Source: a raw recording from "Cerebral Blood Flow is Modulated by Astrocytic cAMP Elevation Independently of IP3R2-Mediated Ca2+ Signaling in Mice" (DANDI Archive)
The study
The authors ask whether a rise in cAMP in mouse cortical astrocytes, which wrap the brain's blood vessels, changes vessel diameter, and whether that needs calcium release through the IP3 receptor type 2. Across the collection, astrocyte cAMP, astrocyte calcium or labelled plasma was imaged in awake or anaesthetised mice; light-driven cAMP production, knockouts, startle and whisker stimulation are compared.

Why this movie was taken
It is one of several whisker-stimulation recordings (30 s, 1 min or 2 min) and was not chosen for what it shows. A male C57BL/6J mouse, 20 weeks old, received 1 min of whisker stimulation; the start time is not stored, and whether it was awake is not stated. Somatosensory cortex is seen from above with a one-photon macroscope (560 nm excitation). Pink Flamindo in astrocytes brightens as cAMP rises; vessels are dark and single cells are not resolved. Left: fluorescence. Right: smoothed change from the first 40 s, black -2% to white +2%, slow trend removed. Blood volume, movement and bleaching also alter brightness; motion was not corrected. 160 frames cover 0 to 636 s, about 4 s apart, each averaging 10 of every 20 raw frames (5 Hz). No scale; orientation may be rotated or mirrored.

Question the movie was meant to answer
Does astrocyte cAMP signal in the cortex change during a recording that includes whisker stimulation, and if so when, where and in which direction?

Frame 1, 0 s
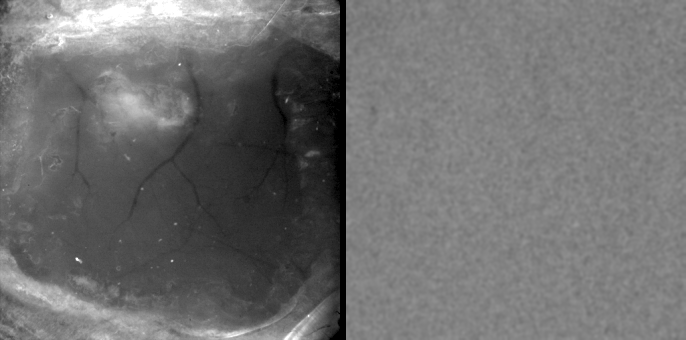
Astrocytes tile this patch of somatosensory cortex and wrap its vessels with endfeet, so they sit between active neurons and the blood supply. In other work, noradrenaline, adenosine and other transmitters act on Gs-coupled receptors to drive adenylyl cyclase in astrocytes, and phosphodiesterases then clear the cAMP over seconds to minutes. Whisker deflection excites barrel cortex through the thalamus and can also arouse the animal, so a cAMP response could be confined to the barrel area or spread across the cortex through noradrenaline. The same stimulus dilates arterioles, and the extra haemoglobin absorbs light and could dim Pink Flamindo without any fall in cAMP.

Branching surface vessels cross the exposed cortex as dark lines because blood absorbs light and the sensor is in astrocytes. One patch between two of the upper vessels glows much more strongly, probably from dense sensor expression around an injection site, though autofluorescent or damaged tissue could look similar; brightness there does not by itself mean high cAMP. The bright rim is probably bone or cement bordering the window.

Astrocyte cAMP is at its reference level: the change map is nearly even, with only fine grain and no distinct responding region. This frame belongs to the baseline, so that flatness is largely expected and does not reveal absolute cAMP.

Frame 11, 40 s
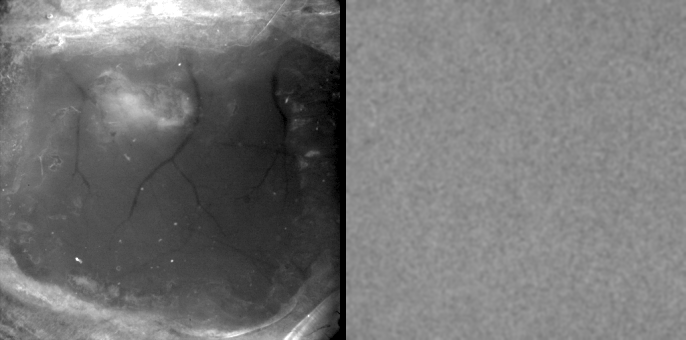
Astrocyte cAMP shows no resolved change through the baseline. The change map dips and recovers by a few tenths of a percent, and at 40 s it stands slightly above the earlier frames, but this lift is barely beyond the flicker and has no focus. It extends over the bright rim as well as the cortex. A barrel-area response should have a patch-like origin, and even a brain-wide noradrenergic signal should stop where astrocytes stop, so a shared cause such as lamp or detector fluctuation is more likely than cAMP synthesis. A very early global rise cannot be excluded until later frames show whether it grows.

The surface vessels keep their course and apparent width, and no vessel-shaped dimming appears in the map, so there is no sign of a large blood-volume change either. Small diameter changes would be missed at this scale.

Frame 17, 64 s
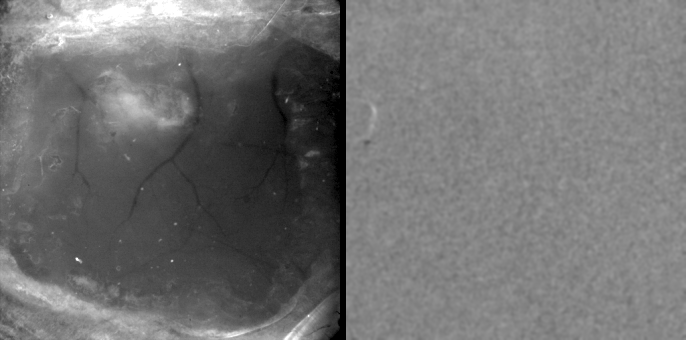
Astrocyte cAMP still shows no resolved change across the exposed cortex. The slight lift at 40 s did not grow: the whole map drifts back within a few tenths of a percent, rim included, which weakens the idea that it was the start of a global cAMP rise.

The one persistent change is a thin brightening arc with a small dark spot just beneath it, at the lateral margin of the window. It is faint by 48 s, wavers, and is clearest at 60 to 64 s. Astrocytes are unlikely to be its source, because cAMP made across a coupled astrocyte territory should give a diffuse patch, whereas a sharp curve paired with dimming suggests an edge shifting slightly, perhaps fluid or a bubble at the window margin. A local vessel or tissue movement is also possible.

The surface vessels keep their course and apparent width, with no vessel-shaped dimming. Whether whisker stimulation has begun cannot be told from this.

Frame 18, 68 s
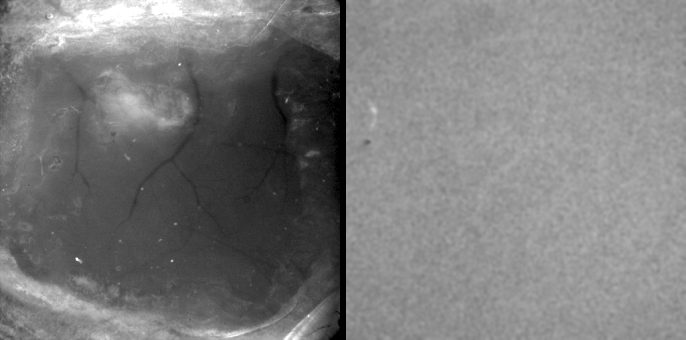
Cortex has begun an optical response that bone and cement share only partly. Within 4 s the cortex brightens by about 0.25 to 0.35%, most on the side away from the marginal arc, while the upper and lower rims gain only about 0.1 to 0.15%. A lamp or detector change should brighten tissue and rim by the same fraction, so part of this step probably arises in the brain. No patch stands out in it.

Blood is a likely contributor, because the lower branch of the central vessel already lightens by about 0.1% against its neighbours. At 560 nm deoxygenated haemoglobin absorbs more light than oxygenated haemoglobin, so fresh arterial inflow would brighten veins and weakly affected tissue. Astrocyte cAMP is less likely to move this fast: in mouse cortex, driving noradrenergic axons for 3 to 5 s gave no significant Pink Flamindo rise, whereas more than 10 s did (PMC6981284). A cAMP rise should persist and grow over the coming frames.

The marginal arc shrinks to a fragment while its dark spot remains, which still fits a local edge or fluid shift.

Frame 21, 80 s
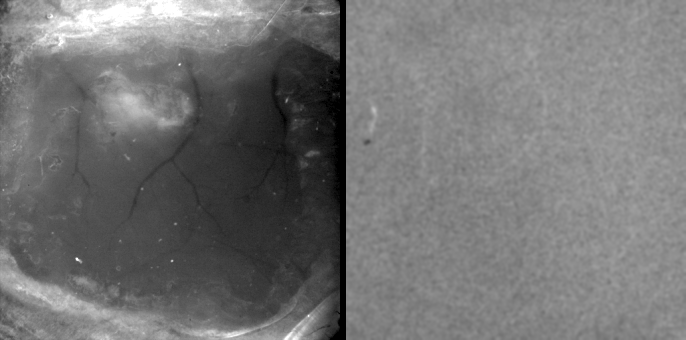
Cortical blood flow responds now, probably to the whiskers. Two linked signals appear within about 12 s. The central vessel with its bend and the vessels on either side lighten by 0.1 to 0.17% against the tissue beside them, strongest at 72 to 76 s and weaker but still present in the central vessel and the one nearer the arc at 80 s. Meanwhile the cortex below the brightly fluorescing patch, extending toward the arc, dims to about 0.2% below the cortex on the other side.

Functional hyperaemia explains the pair well: extra blood in small vessels absorbs the sensor's light in the active region, while faster inflow washes deoxygenated haemoglobin out of the draining veins, so they absorb less. The lightening vessels are therefore probably veins. Awake rats show the same rise in blood volume and fall in deoxyhaemoglobin during whisker-pad stimulation (PMC3556776). Other whisker-stimulation recordings in this collection develop lightened vessels and usually a dim region at this same time, so the stimulus probably began near 60 s.

The cortex shows no sideways shift large enough to matter, which argues against movement. A fall in astrocyte cAMP could add to the dimming but would not lighten vessels. The broad lift at 68 s fades, so it gives no lasting cAMP rise.

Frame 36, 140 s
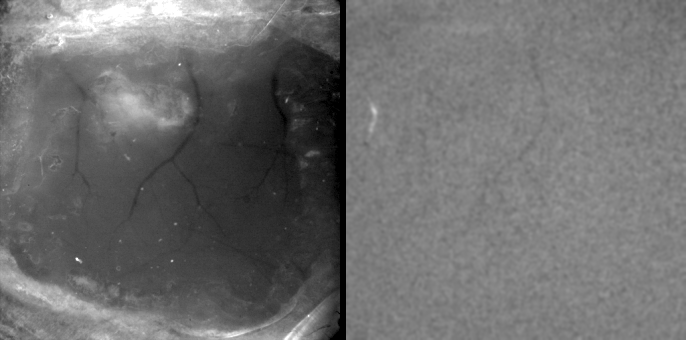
Blood reverses its signal in the surface vessels as the regional hyperaemia ends. The dim cortex below the brightly fluorescing patch stays about 0.2% darker than the other side until about 124 s, then recovers to about 0.07% by 140 s. This dimming has lasted roughly a minute, the length of the stimulus, which fits extra blood sustained while the whiskers drive barrel cortex. In companion recordings the change ends earlier with 30 s and, in this same mouse, later with 2 min of stimulation, so the whiskers were probably released near 120 s.

Venous oxygenation follows its own course. Vessel lightening continues at 84 to 100 s and fades by about 104 s, slightly later in the lateral vessel opposite the arc. A dark trace then appears in the central vessel's lower branch from 124 s and reaches the bend and trunk by 132 to 140 s, at about 0.1%. Veins would darken this way if flow drops while oxygen use stays high; slight widening is also possible, but no width change is resolved.

Astrocyte cAMP shows no rise confined to cortex through this period, although extra blood could mask a small one in the dim region. The shared darkening by 140 s includes the rim. The marginal arc persists while its dark spot fades.

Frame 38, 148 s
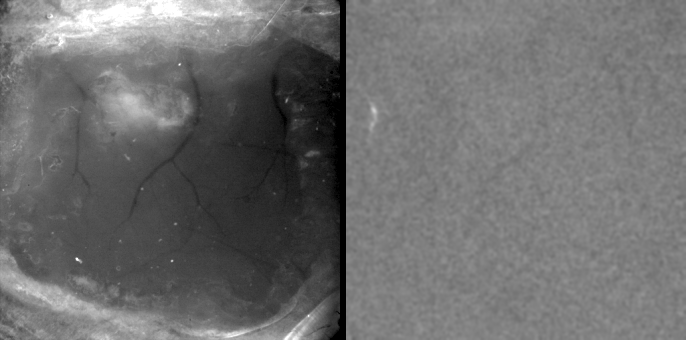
Blood in the surface vessels still absorbs extra light after the hyperaemia, so the darkening seen at 140 s is sustained. At 144 to 148 s the central vessel's trunk, bend and lower branch stay about 0.05 to 0.14% darker than the tissue beside them, and the vessels on either side are slightly darker too. The trace looks weak at 148 s because it lies close to the grain of a single frame, and the frames give no sign of a change travelling along the vessel.

Darkening shared by several vessels just after the cortical dimming recovers suits a post-stimulus phase in which venous blood carries less oxygen. In other work, blood volume can also dip below baseline after brief whisker stimulation in mice (PMC12604857). No width change is resolved, and in-plane tissue movement is too small to explain the trace.

Astrocyte cAMP shows no resolved change: the region that had dimmed is almost level with the rest of the cortex, with no patch left behind. The marginal arc persists.

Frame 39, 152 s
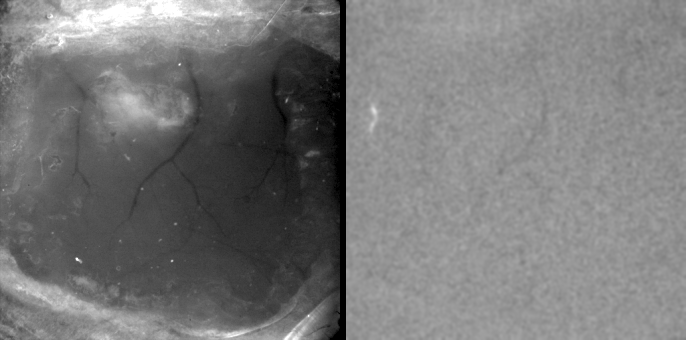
Astrocyte cAMP is unlikely to explain the broad brightening at 152 s. The change map lifts by about 0.3 to 0.45% within 4 s, but the rim gains at least as much as the cortex, which has no barrel-like patch. Cortical astrocytes cannot brighten bone or cement, so a lamp or detector change fits better. The step at 68 s differed, since cortex then gained more than the rim.

Blood in the surface vessels still absorbs relatively more light: a faint dark line again marks the central trunk, bend and lower branch, about 0.1% below the adjacent tissue, and the side vessels are slightly dark. A lamp change brightens vessel and tissue by the same fraction, so the line points to blood, most simply veins carrying less oxygen after the hyperaemia, or slight widening. No width change is resolved.

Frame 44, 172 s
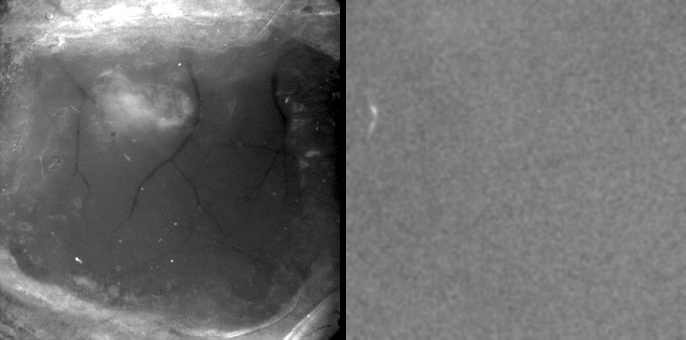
Blood in the surface vessels recovers gradually from its post-stimulus darkening. The central vessel stays about 0.1% darker than adjacent tissue at 156 s, lightens slowly and nears baseline by about 172 s, so the dark phase lasts roughly 45 s. Such a slow return suits venous oxygenation or calibre settling after a minute of hyperaemia.

Astrocyte cAMP still shows no resolved change. The lift of 152 s holds to 168 s without becoming confined to cortex, then the whole map dims by about 0.2 to 0.3% within 4 s, rim included. Phosphodiesterases would probably clear cAMP more gradually, and not where sensor-bearing astrocytes are absent, so a shared light or detector change fits better. The dimming is somewhat stronger in cortex on the side of the marginal arc, so a small added blood-volume effect there is possible. The marginal arc persists.

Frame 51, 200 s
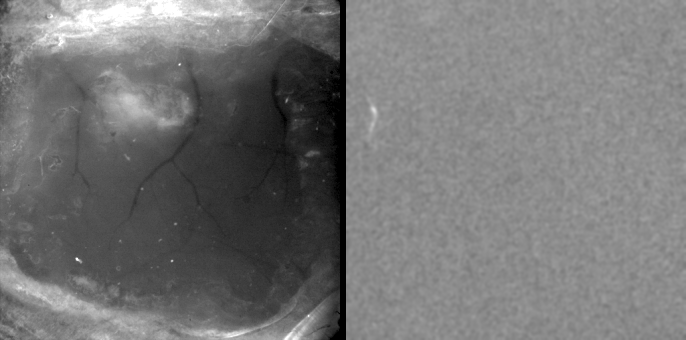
Astrocyte cAMP still shows no resolved change across the cortex. The change map stays slightly dark to 180 s, lifts a little at 184 to 188 s, is darker again by 192 to 196 s and lifts once more at 200 s, by about 0.1 to 0.2% and with the rim included. A cAMP rise would probably build and decay over many seconds within astrocyte-bearing tissue, so these repeated reversals strengthen the case for lamp or detector fluctuation and make the 200 s lift a poor candidate for a response.

Blood in the surface vessels gives no clear vessel-shaped signal, so the central vessel has largely settled. Cortex beside the marginal arc remains about 0.1% dimmer than the opposite side in most frames to 196 s. A little extra blood in small vessels there is possible, but the difference is half that of the earlier hyperaemia and trend removal could produce it. A small or slow cAMP change could still be hidden by the flicker and the trend removal.

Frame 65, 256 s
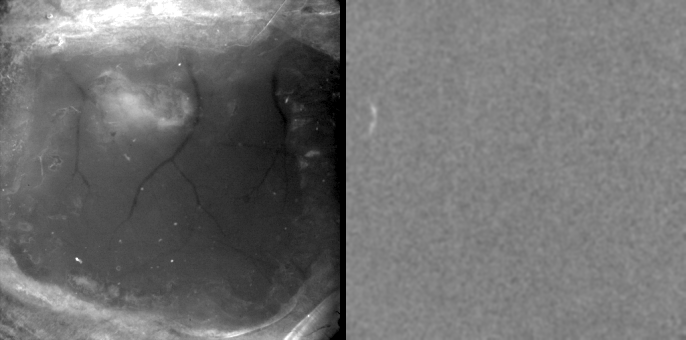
Astrocyte cAMP again shows no resolved change, neither a barrel-like patch nor a broad rise confined to cortex. The change map dims at 208 s, recovers slightly by 220 to 232 s, then settles darker by 248 to 256 s, all within about 0.2% and across the rim as well as the cortex. The slight late darkening is therefore not evidence of falling cAMP; lamp fluctuation or imperfect trend removal would explain it as well.

Blood in the surface vessels gives no sustained signal. At 220 s there are hints of a dark smudge near the upper central trunk and a pale streak near its lower branch, but both are close to the grain and gone by 228 s, so they do not establish another vascular swing.

The hyperaemia of 72 to 124 s suggests stimulation ended about two minutes before this. A slow astrocyte response outlasting the whisker input, if large enough to see, should probably have appeared by now in cortex free of extra blood; none has. The marginal arc persists.

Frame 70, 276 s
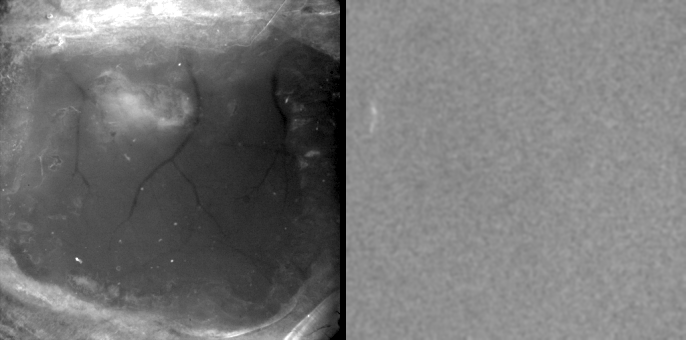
Astrocyte cAMP still shows no established change, although the newest lift is slightly uneven. The change map brightens at 264 s, slips back at 268 s, then lifts again at 272 to 276 s by a few tenths of a percent, so most of it repeats the earlier flicker. At 276 s the lift is a little stronger across the central and lower cortex and the side away from the marginal arc, with no sharp border or barrel-like patch.

A broad cAMP rise, perhaps driven by noradrenaline, could begin this way, but the gradient runs into the dim window margin. Slightly more stray light would also give a larger fractional change where the tissue is dim, and a small loss of absorbing blood could brighten cortex too. Only persistence and growth within the cortex would favour cAMP.

Blood in the surface vessels gives no vessel-shaped signal, so no vascular swing accompanies the lift. The marginal arc persists, somewhat weaker.

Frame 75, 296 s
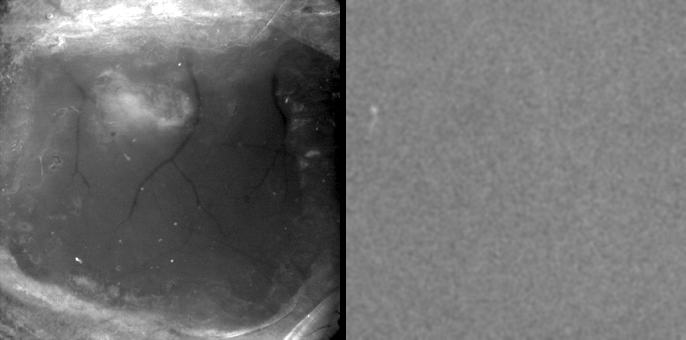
Astrocyte cAMP still shows no established change, and the uneven lift at 276 s fails the test of persistence and growth. The brightening holds to about 284 s, drops at 288 s, partly returns at 292 s and drops again at 296 s, each step only a few tenths of a percent and shared by the rim. Astrocytes would have to make and clear cAMP within single 4 s steps to follow this, so lamp or detector fluctuation remains the better explanation.

At 296 s the cortex looks marginally darker around and below the brightly fluorescing patch than toward the edges. Added blood in small vessels could dim the sensor there, and a cAMP fall is possible, but the difference is close to the grain and rests on one frame.

Blood in the surface vessels gives no vessel-shaped signal, so nothing supports a larger vascular response. The marginal arc shortens toward its upper end, without any spread into neighbouring cortex.

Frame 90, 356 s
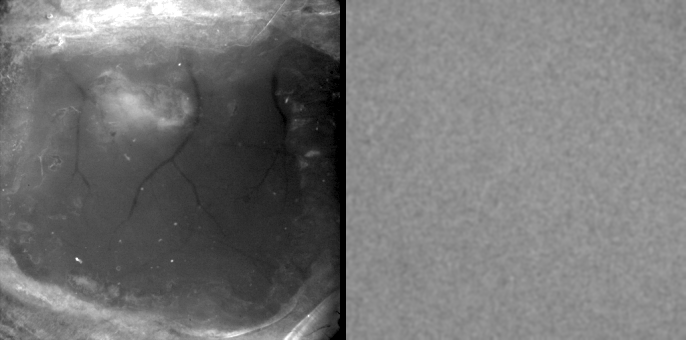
Blood in the central surface vessel absorbs slightly less light for about 12 s. At 320 to 328 s its trunk, bend and lower branch together lighten by about 0.07% against adjacent tissue, roughly half the earlier response, and the trace is gone by 336 s. The brightly fluorescing patch dims faintly over the same seconds. That pairing resembles the response near 72 s on a smaller scale, so it may be a brief spontaneous hyperaemia, perhaps with arousal or movement of the animal, which nothing here records.

Astrocyte cAMP still shows no established change in any part of the cortex. The change map drops by nearly 0.2% at 328 s, stays low to 344 s, then lifts by about a third of a percent to 356 s, with the rim included throughout and no barrel-like focus. Drift in light or in the trend removal fits these steps better than cAMP being cleared and remade.

The marginal arc shrinks to its upper spot and is lost by 344 s. This slow, local fade without spread still suits fluid or an edge settling at the window margin better than astrocyte signalling.

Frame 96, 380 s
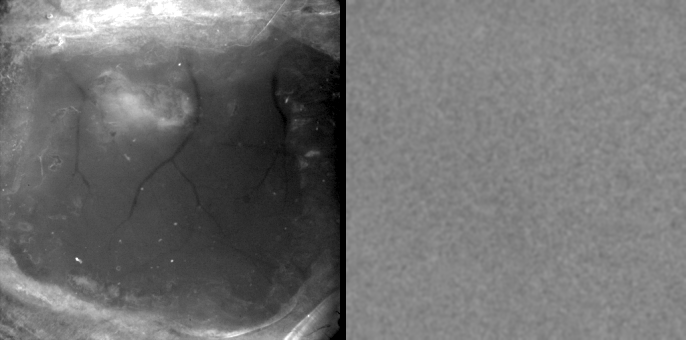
Astrocyte cAMP still shows no established change, and the lift at 356 s did not persist. The change map slips back by 360 to 364 s, partly recovers at 368 s, then wavers to a slightly darker level at 380 s. These steps are about 0.1% or less and shared by the rim, so they continue the light or detector fluctuation rather than show astrocytes making and clearing cAMP.

At 380 s the central and lower cortex looks marginally darker than the edges. A little more blood in small vessels could absorb the sensor's light there, but the difference is close to the grain and was not building steadily through the preceding frames.

Blood in the surface vessels gives no established vessel-shaped signal, so the earlier swings of the central vessel do not clearly recur. The marginal arc stays absent.

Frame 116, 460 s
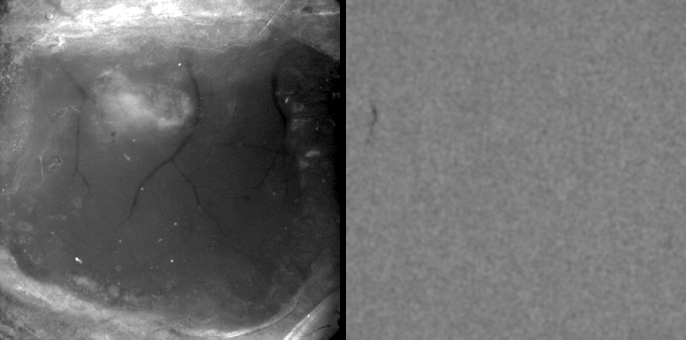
Blood in two surface vessels may briefly absorb less light, while astrocyte cAMP still shows no established change. At 416 to 420 s faint pale streaks follow the upper central trunk, by about 0.07%, and at 420 s the lateral vessel opposite the marginal arc, by about 0.1%; they are gone by 424 to 428 s. The brightly fluorescing patch dims by a similar amount over the same frames. A small, brief hyperaemia could do both, as at 320 to 328 s, but the streaks barely exceed the grain and the lower branch does not join in. No width change is resolved.

From about 440 s the same patch is again slightly dimmer than the tissue around it, with no vessel trace. A little more blood, a focus change or a small cAMP fall could cause this. The change map is slightly darker by 460 s, rim included, so that general darkening does not indicate falling cAMP.

At the margin where the bright arc faded, a dark arc emerges faintly by 408 s and strengthens to 448 to 460 s. Such a slow reversal without spread suits a drifting edge or fluid, possibly shaped by trend removal, better than astrocyte signalling.

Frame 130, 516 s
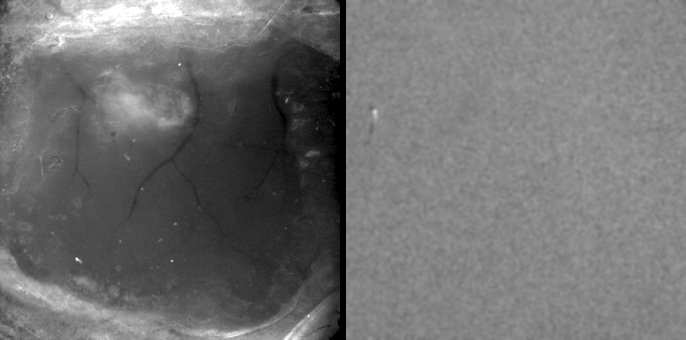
Tissue in the brightly fluorescing patch between the upper vessels holds a faint dimming, about 0.1% below its surroundings. It builds from the slight deficit already present by 460 s, is deepest at 476 to 488 s and remains in most frames to 516 s, while the rest of the map first drops and then lifts, so the shared light fluctuation does not explain it alone. The patch dimmed by a similar amount during the hyperaemia of 72 to 124 s, together with the cortex below it.

Extra blood in small vessels may therefore be absorbing light again, as in a weak hyperaemia. Astrocytes there may instead hold slightly less cAMP, or a small focus shift may act on this bright, structured tissue. No surface vessel clearly changes with it. Cortex away from the arc brightens by about 0.1% relative to the rim at 492 to 508 s, then returns; a small cAMP rise is possible, but similar excursions occur by chance in this recording.

The marginal dark arc breaks up by about 472 s, and a bright spot replaces it from 488 s, strengthening to 516 s. This second reversal further favours a moving edge or fluid over astrocyte signalling.

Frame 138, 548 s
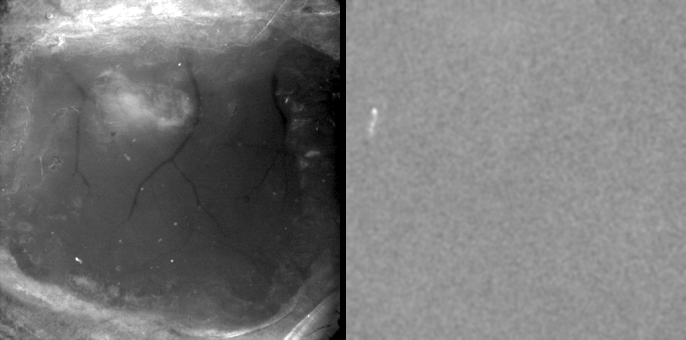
Astrocyte cAMP still shows no established change. The change map slips darker by 524 to 528 s, recovers, then climbs to a level a few tenths of a percent higher at 548 s, with the rim included and no barrel-like patch. A broad noradrenergic cAMP rise could start with such a lift, but the rim gains as much as the cortex and earlier shared lifts all reversed, so light fluctuation remains the better reading unless this one grows within the cortex.

The tissue in the brightly fluorescing patch stays faintly dim to 528 s and is level with its surroundings from 532 s. The dimming was therefore reversible, which weakens steady bleaching as its cause but still cannot separate slightly more blood, a focus shift or a small cAMP fall. Blood in the surface vessels gives no vessel-shaped signal.

At the margin, the bright spot lengthens by 528 s into an arc resembling the early one and strengthens to 544 to 548 s, while the dark trace beneath fades. This return along the same sharp line, without spread into cortex, again favours a shifting edge or fluid over astrocyte signalling.

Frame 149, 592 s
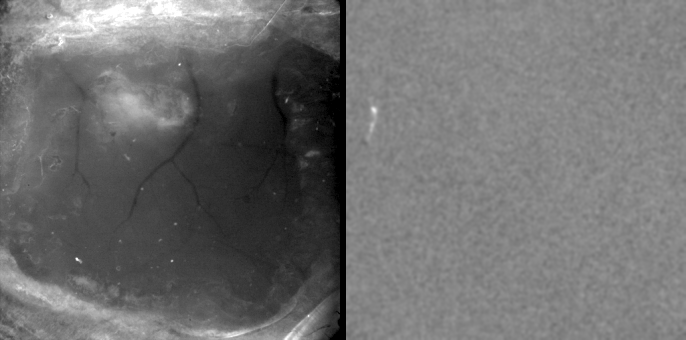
Astrocyte cAMP still shows no established change, and the lift at 548 s did not grow within the cortex. The change map holds that level to about 556 s, then slips darker unevenly, by a few tenths of a percent, to 592 s. The rim darkens too, so a shared light fluctuation or imperfect trend removal explains this better than phosphodiesterases clearing cAMP, especially as no preceding rise was established.

From 568 s the central and lower cortex looks marginally darker than the upper edge. Slightly more blood in small vessels could absorb the sensor's light there, and a small cAMP fall is not excluded, but the difference is diffuse and close to the grain. Blood in the surface vessels gives no vessel-shaped signal, so no larger vascular swing supports it.

The bright marginal arc persists and reaches slightly farther along its line by 592 s, without spread into cortex.

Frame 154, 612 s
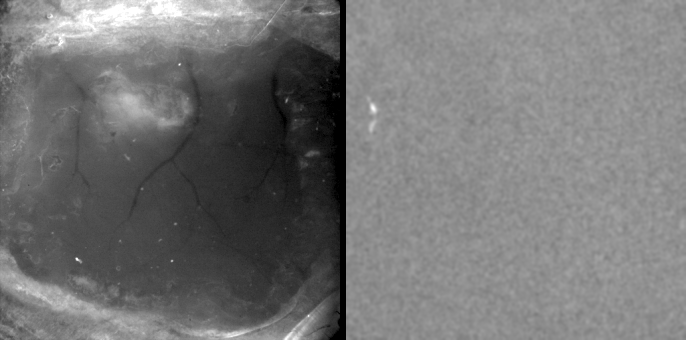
Astrocyte cAMP still shows no established change. The change map lifts at 596 s, drops at 600 s and climbs back by 608 to 612 s, each step a few tenths of a percent or less and shared by the rim, so light or detector fluctuation again explains it better than rapid synthesis and clearance of cAMP. The marginally darker central and lower cortex noted at 592 s is less clear once the map lifts, which leaves little support for a lasting rise in small-vessel blood or a cAMP fall there.

Blood in the surface vessels gives no vessel-shaped signal. The whisker stimulus probably ended near 120 s, and its clear effect was on blood. Astrocytes either made too little extra cAMP to separate from this flicker, made it where blood absorption hid it, or made none.

The marginal arc splits into two short segments by 608 s, and the upper one extends slightly along the same line by 612 s. Neither spreads into cortex, so a shifting edge or fluid remains likelier than astrocyte signalling.

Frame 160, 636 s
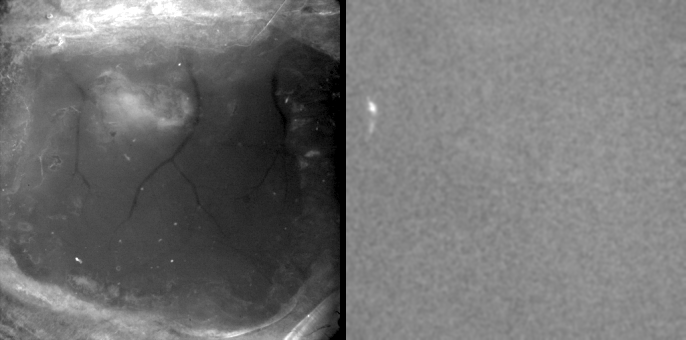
Astrocyte cAMP ends the recording with no established change. The change map dims at 620 s, recovers at 624 s and wavers slightly darker to 636 s, each step 0.1% or less and reaching the rim, with no barrel-like patch and no vessel-shaped signal. The marginal bright spot and its tail persist without spreading into cortex.

Over the whole recording, blood gives the one clear response. A cortical region below the brightly fluorescing patch dims by about 0.2% relative to the opposite side for roughly a minute from 68 s while surface vessels lighten, and the vessels then darken from about 124 to 168 s. Whisker-evoked hyperaemia followed by a deoxygenated phase in the veins probably caused this, since the timing matches a 1 min stimulus beginning near 60 s and companion recordings share the onset.

Whether astrocytes also changed their cAMP cannot be told. Cortex did not rise above the rim by 0.1% for as long as a minute, but a smaller or briefer change would be lost in the flicker, and blood absorption could hide a rise in the active region.

